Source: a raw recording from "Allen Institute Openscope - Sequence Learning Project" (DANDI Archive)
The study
Head-fixed mice on a running wheel passively watch three 2 s greyscale natural movie clips (A, B, C) while two-photon imaging records four visual cortical areas at two depths each. Random-order sessions precede and follow training with the fixed sequence A-B-C. The collection was made to ask whether cortical neurons come to predict a learned sequence, and whether this is common to several areas.

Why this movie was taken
It is one excerpt of many, not chosen for its content, from a random-order session after three recorded training sessions, 60 min in. Awake male mouse 703100, 143 days old, Cux2-CreERT2;Camk2a-tTA;Ai93; area LM, one plane 262 µm deep. GCaMP6f in upper-layer excitatory neurons brightens when a cell fires. Left: fluorescence. Right: dF/F against each pixel's median in this clip, black 0%, white +77%; flickering speckle is noise. 161 frames, about 0.37 s apart, each averaging 4 raw frames, so fast timing is blurred; smoothed, motion-corrected; 1.17 µm per pixel. Onsets (s): A 0.8, 10.8, 18.8, 30.8, 36.8, 40.8, 46.8, 50.9; B 12.8, 28.8, 48.8, 54.9, 56.9, 58.9; C 4.8, 6.8, 8.8, 20.8, 34.8, 38.8, 42.8; grey -1.2, 2.8, 14.8, 16.8, 22.8, 24.8, 26.8, 32.8, 44.8, 52.9. The mouse runs throughout (3 s means 18-30 cm/s).

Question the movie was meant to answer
Which cells, if any, change in fluorescence, when, and is there any relation to the clips or grey screen?

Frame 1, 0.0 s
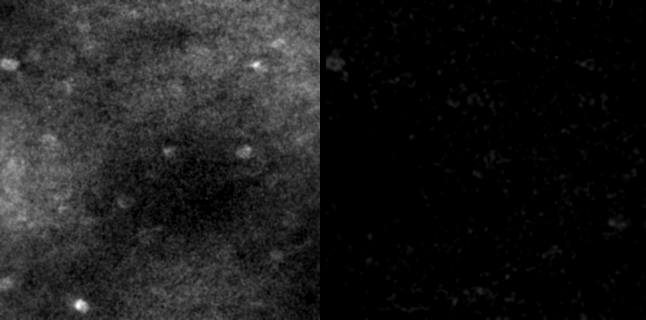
Excitatory pyramidal neurons in mouse LM, a higher visual area that receives strong input from V1, are being filmed 262 µm down, around the layer 2/3 to layer 4 transition. When one of them fires, calcium enters through voltage-gated channels and binds GCaMP6f, so its soma brightens within a fraction of a second and fades over roughly a second. The sparse bright somata sit in a diffuse haze that is probably dendrites and axons plus out-of-focus cells. A few are rings with dim centres, as expected when the indicator is excluded from the nucleus. Resting brightness mixes indicator level, calcium and focus, so the brightest somata, near the lower edge and at the left and upper right, are not necessarily the most active.

The experiment asks whether such cells respond to particular clips, or come to anticipate a trained order. Here the order is random, so expectation carried over from training could be at odds with what arrives.

For now the mouse is running and views grey, 0.8 s before clip A. The population is near its baseline: dF/F is almost dark, with only weak elevation at the left-edge soma and a fainter patch toward the lower right. Running can raise activity in mouse visual cortex, but no widespread firing is evident here.

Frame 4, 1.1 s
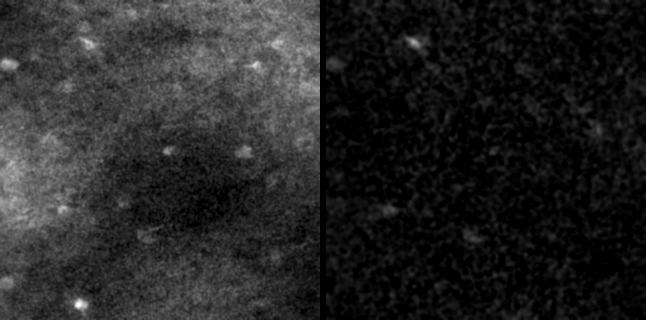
A few neurons fire one after another rather than as a group, and the first do so before clip A arrives. The left-edge soma brightens sharply by 0.4 s, still on grey, holds to 0.7 s and has mostly faded by 1.1 s, a decay typical of GCaMP6f after a short burst. A central soma rises weakly over the same time. Their activity cannot be a response to clip A; spontaneous or running-related drive is likelier, and one event is no evidence of anticipation.

A neuron near the upper left is bright at 0.7 s and remains so now. Because that frame may straddle the 0.8 s onset, its link to A is unresolved. At 1.1 s, weak signals at a lower-left soma and a ring-shaped cell below centre, already faint at 0.7 s, accompany a slight rise in the haze across the plane. This could be the first visually driven input to dendrites and axons, although motion in depth during running could also produce it.

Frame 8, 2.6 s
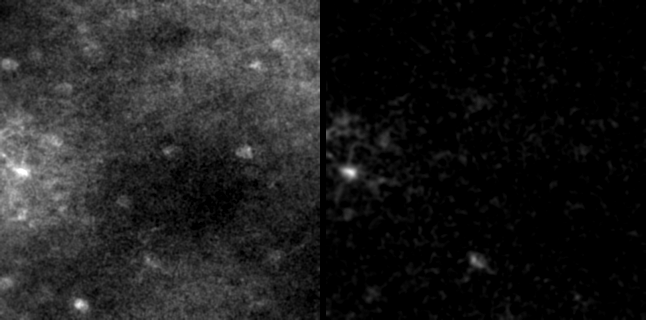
Different neurons fire at different times during clip A, so no single population response marks its onset. The upper-left neuron, bright since 0.7 s, peaks at 1.5 s along with the lower-left soma. Both drop sharply by 1.9 s, and a cell near the lower edge, about 45 µm from the brightest resting soma, is active at 1.5-1.9 s before fading. By 2.2 s the plane is almost quiet.

At 2.6 s, still within A, a left-side neuron lights up strongly, with thin processes extending from its soma. These are probably its dendrites, filling with calcium as spikes spread back into them. The haze around it rises too, while much of the rest of the plane dims, so this looks local. A second soma below centre brightens at the same time.

Such staggered firing could reflect neurons tuned to different moments of the clip, but one presentation cannot separate that from spontaneous activity. Slight depth shifts during running may also add to the weaker changes.

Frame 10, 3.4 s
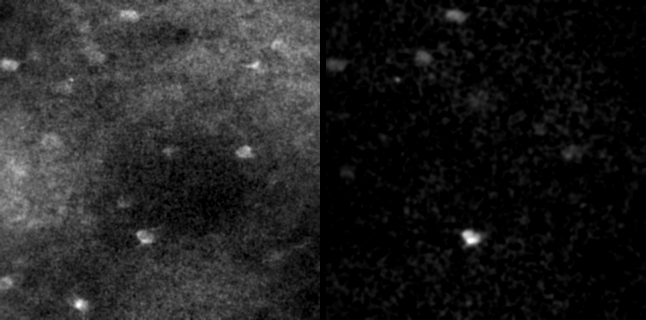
After clip A gives way to grey at 2.8 s, the active set changes again. The left-side neuron fades to roughly half by 3.0 s and is nearly gone at 3.4 s. Its processes and surrounding haze disappear first, fitting faster calcium clearance in thin dendrites, although they were also closer to the noise. The soma below centre fades too.

By 3.4 s a different neuron just above that soma has fired strongly. It was almost invisible at 3.0 s, so low resting fluorescence did not mean an inactive cell. Its notched shape probably reflects GCaMP6f excluded from the nucleus. Weaker rises appear in a soma at the upper edge, one at upper left and the left-edge soma, the last already faint at 3.0 s.

This cluster comes about 0.6 s into grey, so it could be an offset response, a late response to the end of A, or spontaneous or running-related firing. Later A-to-grey transitions can test this.

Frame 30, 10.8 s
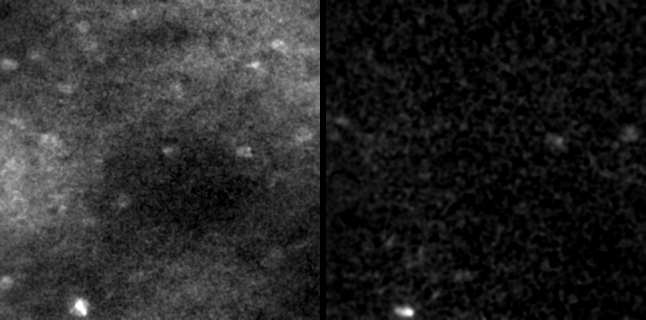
LM shows its first repeating clip response as C plays three times, alongside larger bursts that do not repeat. A small lower-right neuron rises weakly but distinctly at 5.6, 7.4 and 9.3 s, 0.5-0.8 s into each C (dF/F about 13-19%), and did not do so in A. The shared phase suggests tuning to an early moment of C.

The strongest event is the burst of the brightest resting soma, at the lower edge. Dark at 4.5 s, it saturates dF/F at 4.8 s with calcium in dendrites spreading tens of micrometres, then fades over about 3 s. This falls within one frame of C's onset and has no counterpart at the next two, so late grey or spontaneous drive is likelier. A soma right of upper centre also fires at 4.5 s, still on grey.

At 6.0 s, 1.2 s into the first C, a soma below the notched cell fires with a fan of fine dendrites. It lies about 24 µm from the cell active at 2.6 s, so it is a different neuron, and it stays faintly raised through the second C. In the third, a process near the right edge, probably a dendrite, peaks at 9.3 s and a left-side ring-shaped soma fires at 9.7 s.

At 10.8 s a cell just below the brightest soma fires at A's onset, too early to credit to A. The soma keeps its brightness and place, so this is a second neuron rather than tissue motion.

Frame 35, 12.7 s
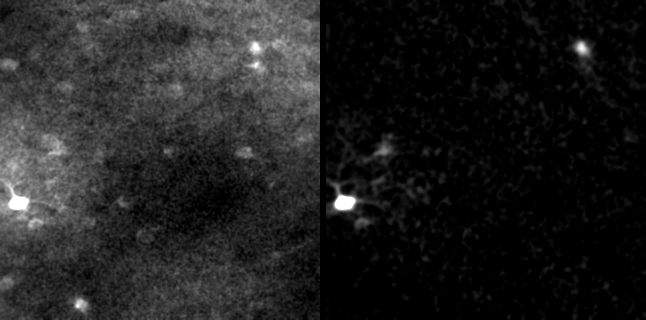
LM neurons fire in sequence during this second clip A, but they are not the ones that fired in the first. The lower-edge signal that was already present at onset fades by 11.5 s. A lower-left soma then fires strongly at 11.5-11.9 s, about 0.7-1.1 s into A, with a weaker soma in the upper centre, and is much dimmer by 12.3 s. Its left-hand neighbour is faint at 12.3 s, then very bright at 12.7 s with calcium in its proximal dendrites, probably from a burst of spikes spreading back into them.

That is 1.9 s into A. The timing echoes the first A, when a lower-left soma peaked 0.7 s in and a left-side neuron lit up 1.8 s in. Those cells lay 35-40 µm away, however, so neither neuron repeats, and the upper-left neuron of the first A stays silent. An upper-right soma also rises only now, at 12.3-12.7 s. B starts too late to explain these rises, but spontaneous firing could. What does recur is the haze, which is raised early in both A clips and peaks near +5% at 11.5 s, probably because shared visual input drives axons and dendrites across the plane.

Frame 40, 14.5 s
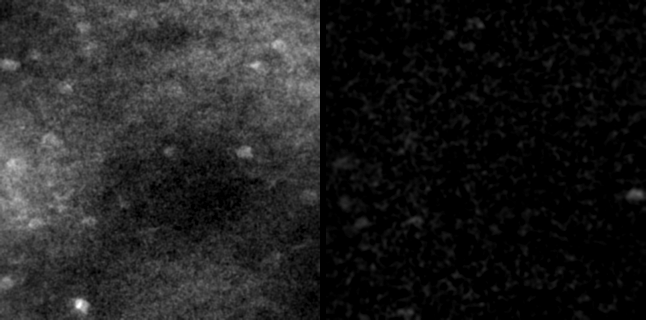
The strongly active left-side neuron probably fires a second burst as clip A gives way to B, then falls silent while B is still playing. Its soma and dendritic signal shrink at 13.0 s, then the soma broadens and the dendrites beside it reappear at 13.4 s, about 0.6 s into B. Decay from one earlier burst would not refill the dendrites, so new spikes are likelier, although the saturated soma hides their size. The signal then drops steadily through 13.8 and 14.2 s to almost nothing at 14.5 s, as expected when spiking stops and calcium is cleared.

This neuron did not fire in the first A, whose left-side cell lay about 37 µm away, so there is no A-to-grey ending to compare it with. B may have driven the extra burst, but spontaneous firing remains possible.

The upper-right soma is nearly back to baseline by 13.4 s. Otherwise B brings only weak, scattered rises: an upper-left soma at 13.8 s, one near the upper edge at 14.2 s and a right-edge soma at 14.5 s. This first B therefore recruits few cells in this plane.

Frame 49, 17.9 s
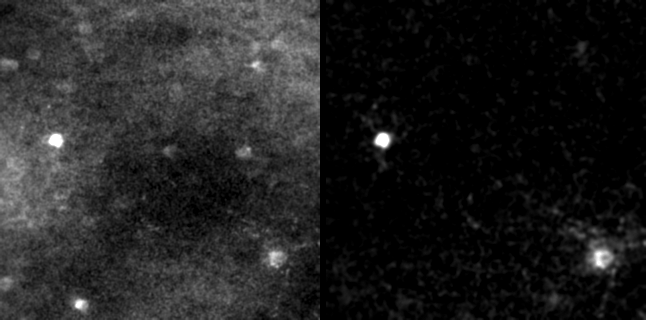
LM neurons keep firing through the long grey period, so strong activity here does not require a movie clip. At 14.9 s a lower-left soma is brightly active after only a faint signal at 14.5 s. That rise straddles the change from B to grey at 14.8 s. Visual signals take tens of milliseconds to reach cortex, so the last moments of B are a likelier trigger than grey onset, with spontaneous firing also possible. Its signal has almost gone by 15.6 s, suggesting a brief burst, and the right-edge soma has also faded.

The plane is then nearly silent, its haze 2-3% below the level during clips, apart from a weak left-side soma at 16.4 s. At 17.5 s, 2.7 s into unbroken grey, a left-side neuron bursts with calcium in dendrites radiating on several sides. It is the cell that fired in C at 9.7 s, so C is not needed to drive it. By 17.9 s a lower-right neuron fires too, with a dim nucleus and calcium in surrounding dendrites. The process that lit up nearby in the third C ran more steeply and stopped short of this then-silent soma, so it probably belongs to another cell. An offset response is unlikely this late, so spontaneous or running-related drive probably explains the pair. Firing 0.9 s before A is not evidence of anticipation.

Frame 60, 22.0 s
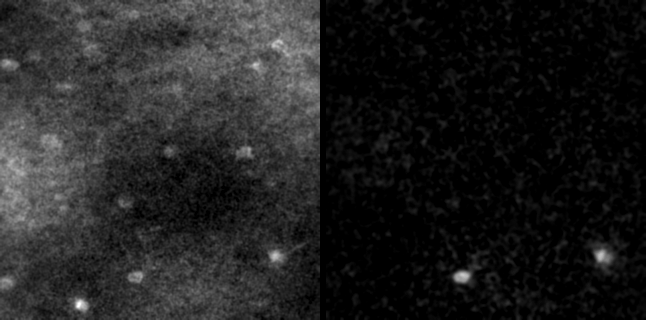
The third clip A recruits little new firing in LM, while the next C brings back two cells from earlier C clips. The strongest activity began in grey: the left-side neuron stays bright at 18.6 s, is faint by 19.4 s and has vanished by 20.1 s. Only weak rises follow, at upper left at 19.4 s and the left edge at 20.5 s, 1.7 s into A.

The lower-right neuron intensifies by 18.6 s, near A's onset, as calcium brightens its dendrites, probably because its burst continued. Its dendrites then mostly clear by 20.1 s, while the soma fades over more than 3 s. Its dim nucleus becomes a bright centre, suggesting that some indicator is nuclear and that calcium entered and left the nucleus slowly; repeated spikes could also prolong the decay.

At 21.6 s, 0.8 s into C, the small neuron just below it rises again, as it did early in all three previous C clips. At 22.0 s, 1.2 s into C, the soma below the notched cell fires strongly, matching its burst 1.2 s into the first C. The small cell now looks tuned to C; the larger one has fired clearly in two of four.

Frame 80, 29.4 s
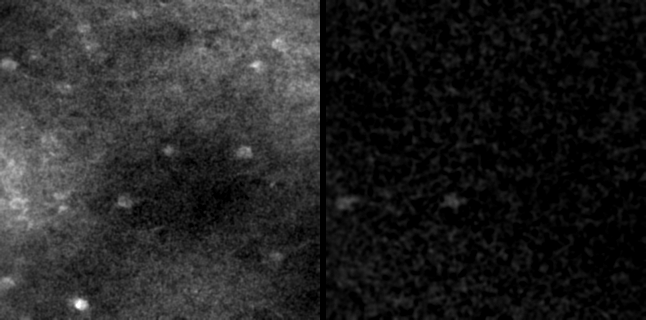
LM falls largely quiet once clip C gives way to six seconds of grey. The soma below the notched cell is almost dark by 23.1 s, 0.3 s into grey, and does not fire visibly again. A left-edge neuron on the lower left, briefly active at 22.3-22.7 s late in C, fades with it. The haze sinks too, to almost 4% below its usual level at 23.5 s, as expected if moving images drive much of the activity in axons and dendrites.

The lower-right neuron fades far more slowly. Its soma and a halo of nearby dendrites are still elevated at 23.1 s, and the soma remains faintly so at 25.7 s, about 7 s after its peak. GCaMP6f unbinds calcium too quickly for one burst to explain this, so continued spiking across A, C and grey is likelier, with slow nuclear calcium perhaps adding to the tail.

At 24.6 s a few small spots light up along a thin upper-left process, probably boutons or spines. Weak patches near the lower edge and right of centre follow before B.

At 29.4 s, 0.6 s into B, a left-side soma and one left of centre rise weakly, as sparse as the first B response, while the haze climbs again.

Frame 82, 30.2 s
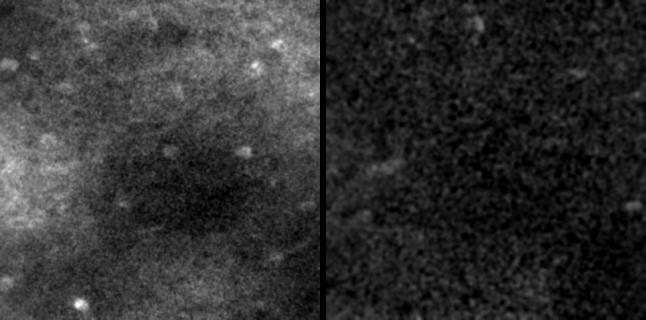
LM gives a weak response during the second half of this clip B that partly repeats the first B. An upper-left soma rises at 29.8 s, 1.0 s into B, and one near the upper edge at 30.2 s, 1.4 s in. Both are the same cells, at the same phases, as in the first B, at similar amplitude, so they may prefer those moments of B. The right-edge soma that rises at 30.2 s lies about 14 µm from the one active in the first B, so that match probably fails. The soma left of centre is back to baseline by 29.8 s, and the left-side soma fades by 30.2 s.

The haze climbs across the plane to about 8% above its usual level at 30.2 s, its highest so far. Visually driven axons and dendrites are the likeliest source: the haze has been higher during clips than grey throughout, and in mouse V1 neuropil responds to visual stimuli more reliably than nearby somata [PMC5519560]. Stationary mice in the same collection show a similar rise during clips, so running-related depth shifts are not needed, though they and stray screen light could add to it. An elongated left-side patch without a clear soma is probably a group of processes.

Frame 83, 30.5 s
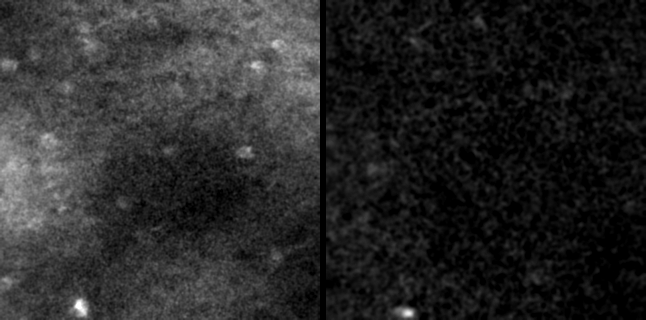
One cell at the lower edge brightens strongly as clip B ends, while the weak group seen 0.4 s earlier mostly subsides. The new signal lies about 10 µm beyond the brightest resting soma, which keeps its place and brightness, so a neighbouring neuron firing a burst is far likelier than sideways motion. It sits exactly where a cell fired at A's onset at 10.8 s, so this is probably the same neuron.

At 1.7 s into B and 0.3 s before A, this cannot be a response to A. Both of its bursts began around an A onset, but A was not predictable in random order, so two coincidences do not show anticipation.

The right-edge soma is almost gone, the upper-edge soma is faint and the haze halves together. A shared fall in visual drive late in B would do this, and so would a brief depth shift.

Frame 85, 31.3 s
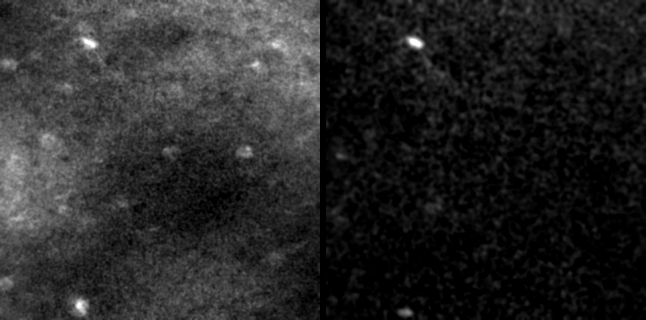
An upper-left neuron fires strongly as clip A begins, and it is the same cell that was active around the start of the first A. It is weak at 30.5 s and moderate at 30.9 s, then very bright at 31.3 s, 0.5 s into A. A thin process running from its soma toward the centre of the plane also brightens. This is probably a dendrite filling with calcium during a burst of spikes, and such a local rise is hard to explain by tissue motion.

The cell peaked 0.7 s into the first A, so it may prefer early A. It was silent in the second and third, though, and in both cases its signal was already climbing before A could have reached cortex. Spontaneous firing that happened to straddle two A onsets is therefore just as likely, and in random order the early start does not establish anticipation.

The lower-edge cell brightens further by 30.9 s, then fades by 31.3 s. Its rise began in B, so A did not start it.

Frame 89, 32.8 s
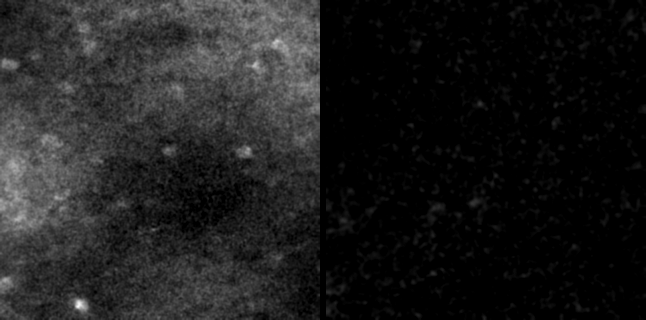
The upper-left neuron stops firing while clip A is still playing, so its burst belongs to the early part of the clip at most. Its dendrite is back to baseline by 31.7 s, while the soma dims steadily and is only a trace by 32.4 s. This roughly one-second decay fits GCaMP6f after a brief burst, with calcium leaving the thin process sooner, although its weaker signal also meets the noise first.

As it fades, a soma just below centre rises modestly at 32.0-32.4 s, 1.2-1.6 s into A, and nearly vanishes by 32.8 s. It did not fire in the earlier A or C clips, so it gives no sign of tuning. The faint, diffuse rise to its left at 31.7-32.4 s could be neuropil activity or a small depth shift. A soma cut by the left edge is also weakly raised at 32.0 s.

None of the strong late bursts of the first two A clips recurs. The plane is almost quiet as grey arrives, too early to judge any offset response.

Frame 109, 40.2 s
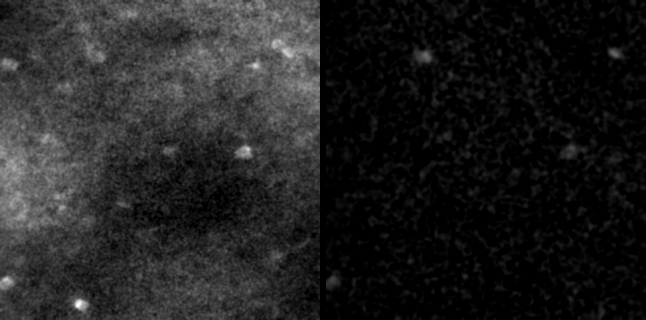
LM neurons keep firing sparsely, but one cell answers both C clips. The small lower-right neuron that rose early in every previous C does so again at 35.4 and 39.5 s, 0.6-0.7 s in, at about 20% dF/F, and stays quiet in A and grey. This is the best evidence so far for clip tuning here.

In grey, a soma cut by the left edge peaks at 33.1 s, only 0.3 s after A, and fades by 34.3 s; the strong cluster that followed the first A does not return, which argues against a reliable offset response. During the first C, a soma below and left of centre is faintly raised at 35.4 s and a small one left of centre is active at 36.5 s.

At 37.6 s, 0.8 s into A, a lower-left soma brightens. It is not either of the cells that fired strongly in the first two A clips, though it rose weakly 0.7 s into the second. At 38.4 s, late in A, weak signals appear right of centre and at the right edge.

At 40.2 s, 1.4 s into the next C, upper-left and upper-right somata brighten, with weaker rises right of centre and at the left edge. The upper-left cell, which fired on grey at 3.4 s, is not the one active at 31.3 s, about 20 µm away.

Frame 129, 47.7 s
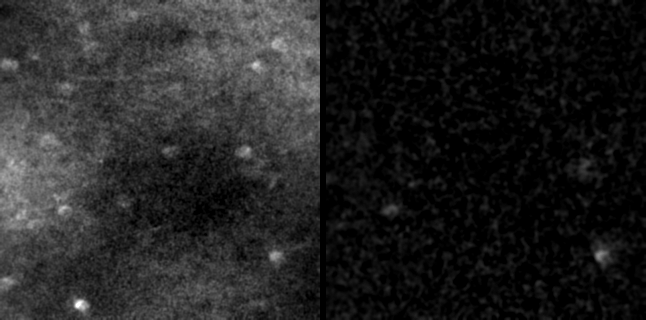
LM again fires as single cells in succession, and C again recruits the same small neuron. At 41.3 s, 0.5 s into A, the upper left-edge neuron that fired on grey at 0.4 s is intensely bright, with calcium in short dendrites leaving its soma, probably after a strong burst; it is dark again by 42.8 s. The lower-right neuron and its dendrites are then active exactly as C begins, so late A or spontaneous drive is likelier.

At 43.6 s, 0.8 s into C, the small cell beside it rises by 16%, completing a response in all seven C clips at 0.5-0.8 s and never in A, B or grey. At 43.9 s the upper-right and right-of-centre somata rise together, as they did 1.4 s into the previous C. The upper-right cell was also faintly raised in the C before that, but the first three C clips showed no such pair, so any tuning is unreliable.

The cell beside the brightest lower-edge soma peaks 0.3 s into grey after a faint start at the end of C; having also fired around A onsets, it seems not clip-specific. At 47.7 s, 0.9 s into A, the lower-left soma of the first A rises modestly, its second response in seven A clips. The lower-right neuron also fires again at 46.9 s, within 0.1 s of A's onset and so not because of it.

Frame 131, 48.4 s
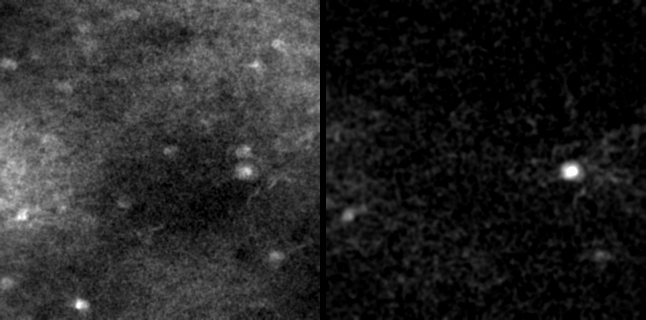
A right-of-centre LM neuron fires a strong burst late in clip A. It shows no signal at 48.0 s, yet is near the top of the dF/F range at 48.4 s, 1.6 s into A and 0.4 s before B, so B cannot have driven it. Faint processes above and below are probably its dendrites filling with calcium. The resting soma just above it stays in place without a matching rise, which argues against motion. The same cell rose weakly 1.6 s into A at 38.4 s, an exact match in phase, but not in the A between or in the first four, so tuning is plausible but unreliable.

On the lower left, the soma active at 47.7 s fades. A soma cut by the left edge flickers at 48.0 s, 1.2 s into A; it also rose weakly at that phase in two earlier A clips, but peaked highest on grey at 33.1 s. A left-edge soma farther down brightens at 48.4 s. The early-then-late pair resembles the second A in timing, but different neurons are involved, and this one also fired late in C at 22.3 s. The lower-right neuron keeps fading, so its burst has probably stopped.

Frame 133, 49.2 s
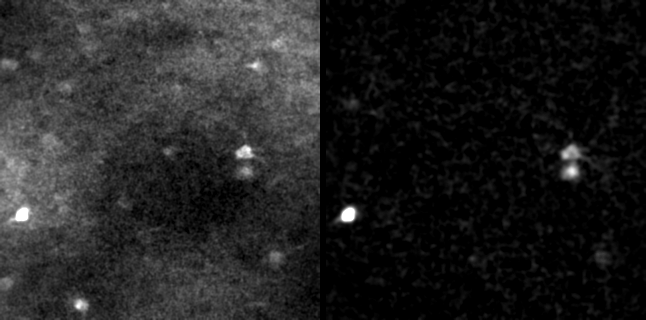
The left-edge neuron on the lower left fires a strong burst as clip A ends. Weak at 48.4 s, its soma saturates the dF/F scale by 48.8 s, with calcium in short processes. B begins only then, and visual delay plus GCaMP6f rise time make late A the likelier trigger. A burst 1.9 s into the second A looked similar, but it came from a neighbour about 15 µm away, while this cell fired in C at 22.3 s, so it is no repeat of an A response. The coming B was unpredictable in random order, so this is not evidence of anticipation. By 49.2 s most of the processes dim while the soma stays saturated, so whether B adds spikes is hidden.

Right of centre, the burst in the lower cell decays while the soma above it rises at 48.8 s and more by 49.2 s, 0.4 s into B, with processes now visible. Its start near the onset leaves A, B or spontaneous drive open. The opposite changes could partly reflect a depth shift, but a second neuron firing is likelier. The lower-right neuron is almost at baseline.

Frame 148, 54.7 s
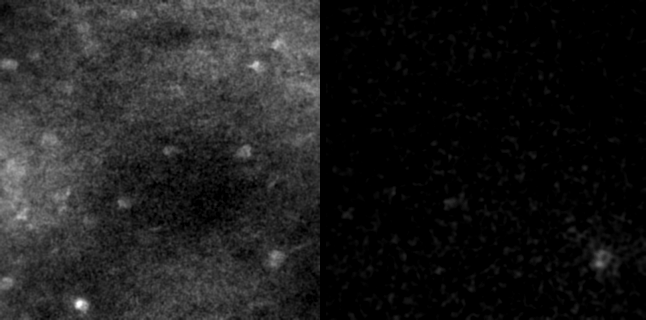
The lower right-of-centre neuron fires late in two nearby A clips, the best support for late-A tuning in one cell. Its first burst fades through B, and it is nearly dark 1.2 s into the next A, then saturates dF/F by 52.5 s, 1.6 s into A. That is the phase of its previous burst and of its weak rise at 38.4 s; it missed the first four A clips and one later. A left-of-centre soma fires in the same frame without having done so late in earlier A clips.

The left-edge neuron is less selective. It dims by 50.3 s, then brightens again by 50.6 s, with calcium back in its processes at 51.0 s, probably from new spikes late in B. It dims slightly and strengthens again by 52.5 s, so spontaneous bursting could explain its late-A matches.

During B, the upper right-of-centre soma peaks at 49.5-49.9 s and a soma below it is active at 49.9 s. An upper-left neuron then rises from silence at 50.3 s to a strong burst at 50.6 s, 1.8 s into B, and is still bright 0.1 s into A, so B rather than A may have driven it.

During grey these bursts fade, leaving the lower-right neuron weakly active by 54.7 s.

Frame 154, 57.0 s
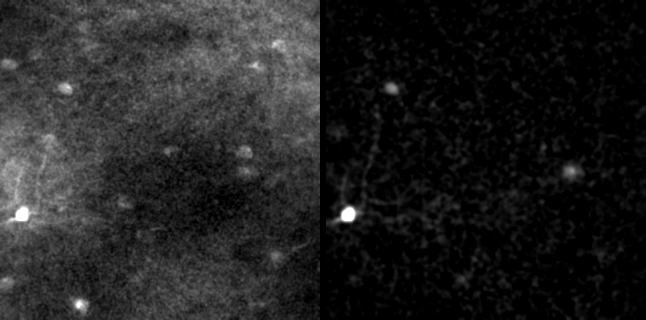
LM cells fire in succession through clip B, and the B echo gains support. The upper-left soma that rose 1.0 s into the first two B clips does so again at 55.9 s, at similar amplitude, having missed only the third; it never rose like this in A, C or grey. A small soma near the right edge rises 0.3 s later. The upper-edge soma at 55.9 s is a different cell from the one in the first two B clips, and fired on grey at 3.4 s. The haze rises with them, as it does in other clips.

A second upper-left neuron fires more strongly at 56.2-56.6 s, 1.3-1.7 s into B. It is the cell that burst 1.5-1.8 s into the previous B. The notched cell below centre fires at 56.2 s, and a lower-left soma rises weakly at 55.5 s. The lower-right neuron, already active on grey, peaks at 55.1 s and fades.

The left-edge neuron then fires a large burst, weak at 56.6 s but saturated at 57.0 s, with calcium in long processes, probably dendrites invaded by spikes. The next B began only 0.1 s earlier, so late drive from the first is likelier. It also burst late in the preceding B, but its late-A bursts argue against B selectivity. The lower right-of-centre neuron is active now too, weakening its proposed late-A selectivity.

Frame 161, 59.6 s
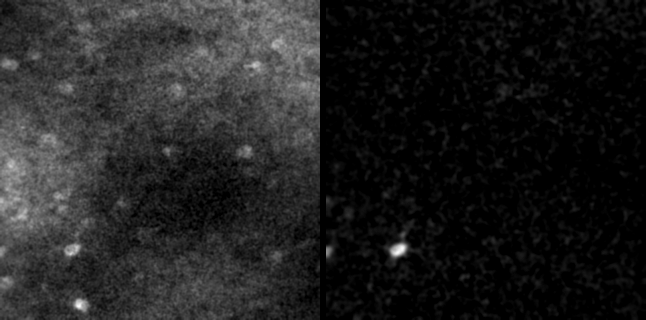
LM's B responses repeat through the last three clips while the left-edge neuron stops bursting. The upper-left neuron that fired late in the two previous B clips is nearly dark at 57.7 s and returns at 58.1 s, 1.2 s into B, reaching about 36% dF/F, so it has now fired in three B clips running, though not in the first two. New spikes are needed after the dark frame, and the rise is local to its soma.

At 59.6 s, 0.7 s into the third B, a lower-left neuron fires abruptly, with a dim nucleus and a short dendrite visible. The same soma rose weakly 0.6 s into the first of these three B clips and 0.8 s into the second, and not in A or C. It is not one of the lower-left cells active in A clips, the nearest of which lies about 40 µm away. Early-B tuning is plausible, but the earlier signals are weak.

The left-edge neuron does not fire again late in the second B, which weakens any late-B preference. Its processes largely clear by 57.3 s, while the saturated soma shrinks through 58.1 s, is about half as bright at 59.2 s and almost gone at 59.6 s. That slow tail suggests a large calcium load, or some continued spiking early in this B. The lower right-of-centre neuron also fades by 57.7 s.

